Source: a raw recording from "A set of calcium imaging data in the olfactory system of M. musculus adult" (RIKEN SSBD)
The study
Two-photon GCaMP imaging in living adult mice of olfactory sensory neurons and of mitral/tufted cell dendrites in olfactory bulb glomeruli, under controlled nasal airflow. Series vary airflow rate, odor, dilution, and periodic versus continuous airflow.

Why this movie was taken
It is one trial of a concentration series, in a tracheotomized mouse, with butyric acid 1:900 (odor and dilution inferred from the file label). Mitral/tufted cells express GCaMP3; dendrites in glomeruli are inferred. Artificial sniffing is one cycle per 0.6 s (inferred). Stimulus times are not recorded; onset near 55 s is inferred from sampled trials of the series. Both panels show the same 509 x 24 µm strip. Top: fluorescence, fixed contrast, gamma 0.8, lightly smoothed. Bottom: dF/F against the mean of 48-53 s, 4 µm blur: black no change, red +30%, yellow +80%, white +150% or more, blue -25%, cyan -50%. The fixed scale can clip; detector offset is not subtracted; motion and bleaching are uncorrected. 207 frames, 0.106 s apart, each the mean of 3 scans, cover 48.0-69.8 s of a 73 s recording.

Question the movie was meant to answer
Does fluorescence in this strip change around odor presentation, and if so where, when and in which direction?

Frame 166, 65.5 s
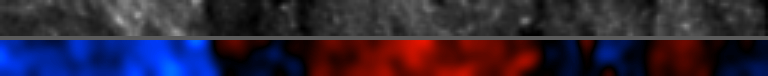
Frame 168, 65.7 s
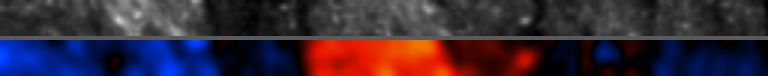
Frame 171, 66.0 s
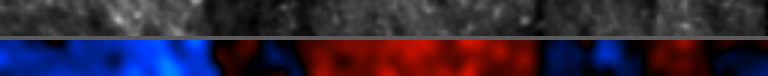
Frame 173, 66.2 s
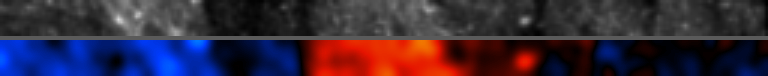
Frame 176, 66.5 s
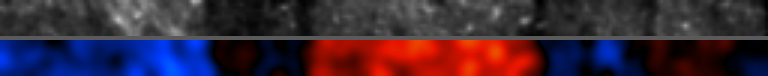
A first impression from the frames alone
An adapted territory revives seconds after the drop, with delayed and growing pulses. Seen: this neuropil rises with the middle at 55.5 s, peaks near +140%, and falls to +15-30% by 61.2 s while odor drive elsewhere continues. After 64 s it pulses about 0.15 s behind the middle. Its peaks then grow from about +20% to +32% at 66.4 s and to +43-49% from 67.0 s, and its troughs rise too, while the middle stays flat. By the end it is often the most active part of the strip. Inference: recovery from receptor adaptation, fading inhibition or a post-odor rebound, all unmasked by each airflow pulse. Growth in one unit with none in its neighbour is hard to explain by odor clearance alone.

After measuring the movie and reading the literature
One odor-processing unit switches back on late
In one recording, a small patch of a mouse's olfactory bulb that had fallen nearly quiet after a strong odor response switched back on four to five seconds after that response began to collapse nearby, and then pulsed steadily with each artificial sniff, later than its neighbour, which did not rise.

This is one event in one trial. No repeat, reference fluorophore, odor record or record of sensory input is available, so its cause and its link to odor offset are untested.

A narrow territory of mitral/tufted dendrites, probably one glomerulus, responds strongly to odor (+135%), fades while its neighbour is still highly active, and lies between +8 and +15% at 64 s. Around 66.6 s it returns. Within about two artificial sniffs its mean rises by about 20 points and its pulses then peak at +40 to +46%. All 18 blocks of the territory rise and none of 33 blocks in the middle do. Of nine territories, it alone shows the large step; the far-right one gains a small 7 points at about the same time, and the other seven do not rise beyond what the baseline gives. The first reader's numbers hold, but 'growing' should be a step and plateau.

The delay of about 0.15-0.16 s is real, but it is not part of the recovery. It is there in 6 of 6 windows before odor, vanishes in 3 of 3 during odor, and is back in 4 of 4 afterwards, before the step begins.

Artefacts fit poorly. There is no lateral movement in the territory, the neighbour's structure does not change across the step, the rise stops at the borders, and pulses enlarge more than the mean. Against this, structure in the dimming territory to the right changes somewhat, the increment resembles the resting image as well as the odor response, and axial drift cannot be excluded. Averaging three scans can shift single peaks, but not cycle means; blur affects only edges.

I favour, at about even odds, a release: a unit adapted or suppressed by strong odor is driven again after odor has largely cleared. The small simultaneous rise elsewhere and the abruptness leave a spontaneous or state-driven change as a serious rival. The middle is nearly, not perfectly, flat, so different odor sensitivity could still rescue simple clearance.

The nearest paper opened reports occasional off-responses of mitral cells and none in external tufted cells. OFF cells around glomeruli and slow glomerulus-specific glutamate dynamics are also known; habituation recovering over minutes does not match. What is left as new is the sequence in one glomerulus's dendrites: response, near-quiet, step-like return at its own pre-odor phase. The source paper could not be read and may show this trial. The decisive test is whether the step repeats and moves with dilution or odor duration.

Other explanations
1. Spontaneous or state-driven up-shift, not tied to odor offset, about 0.25. For: abrupt; a small rise in the far-right unit near the same time (+7 points, midpoint 66.7 s). Against: 7 of 9 territories do not show such a rise, and there is none in 7 s of baseline; that baseline is short.
2. Airflow-driven (mechanosensory) activity with raised gain, about 0.12; overlaps the best explanation. For: the late lag equals the pre-odor lag (6 of 6 and 4 of 4 windows). Against: the lag was back before the step, so it does not explain the step.
3. Smooth odor clearance alone, about 0.1. Against: step in one unit, neighbour nearly flat. For: could hold if the two units differ strongly in sensitivity.
4. Focus drift, motion, bleaching or scaling, about 0.08. Against: no lateral motion, sharp borders, neighbour's structure unchanged across the step (r 0.972 versus 0.971 and 0.985), pulses outgrow the mean. For: structure in the dimming territory to the right (x=550-640) changes somewhat across the step (r 0.928 versus 0.974 and 0.978), and axial drift cannot be excluded without a reference channel.

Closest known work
Nearest: PMC4219419 (opened in passages): mouse two-photon imaging; mitral cells occasionally show off-responses, none detected in almost 1000 external tufted cell-odor pairs. Same: post-odor excitation of bulb output cells. Left as new: in the dendrites of one probable glomerulus, early response, near-quiet, then a step-like return, pulsing at the late pre-odor phase.
PMC3578271 (opened in passages): juxtaglomerular OFF cells with latency following odor duration, and rebound in some inhibited cells. Differs: cell type; inhibited cells resume rapidly.
PMC8059884 (opened in passages): glutamate drive to mitral/tufted dendrites adapts, facilitates or is suppressed differently by glomerulus and odor, some returning slowly after offset. Differs: no late revival in the passages read.
PMC4585128 (opened in passages): habituation after 30 s of odor is mainly peripheral and recovers over minutes. Differs: much slower, longer odor.
PMC3610170 (opened in passages): sniff bursts at offset can imitate responses in awake mice. Differs: here the cycle stays 0.60 s.
PMC7335155 (not opened; abstract only): odor antagonism at receptor neurons; a lead only.

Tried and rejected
- Continued growth to the end: rejected; plateau after about 67 s.
- Delay created by odor or by recovery: rejected; the lag is present before odor in 6 of 6 windows and before the step.
- Strict exclusivity ('one unit only'): narrowed; the far-right unit rises by 7 points and a gap process by about 7.
- Perfectly flat middle: narrowed; -2 points in mean, pulses slightly larger.
- Lateral motion, saturation and uniform brightening: rejected. Axial drift: unlikely, not excluded; structure at x=550-640 changes somewhat.
- Spill-over from the middle: rejected; no rise at x=425-436, 0 of 33 middle blocks rise.
- Changed sniff rate: rejected; 0.60 s period persists.
- Repeat in another trial: unavailable.
- Processing: each frame averages 3 scans, 5.7 frames per cycle, so single-cycle peaks can shift by sampling beat; cycle means and 2-cycle phase fits do not depend on that. The 4-um blur mixes edges only; the less-blurred grey panel gives the same 18 of 18 rise and lags of 0.04-0.18 s (17 of 18 between 0.128 and 0.181; one outlier at 0.036). The fixed dF/F baseline cannot make a late step in one area. The excerpt stops at 69.8 s, so how the state ends is unseen. Gamma-corrected grey gives larger dF/F (about +110-120% late) because the display black level is unknown; sizes rest on the decoded panel.

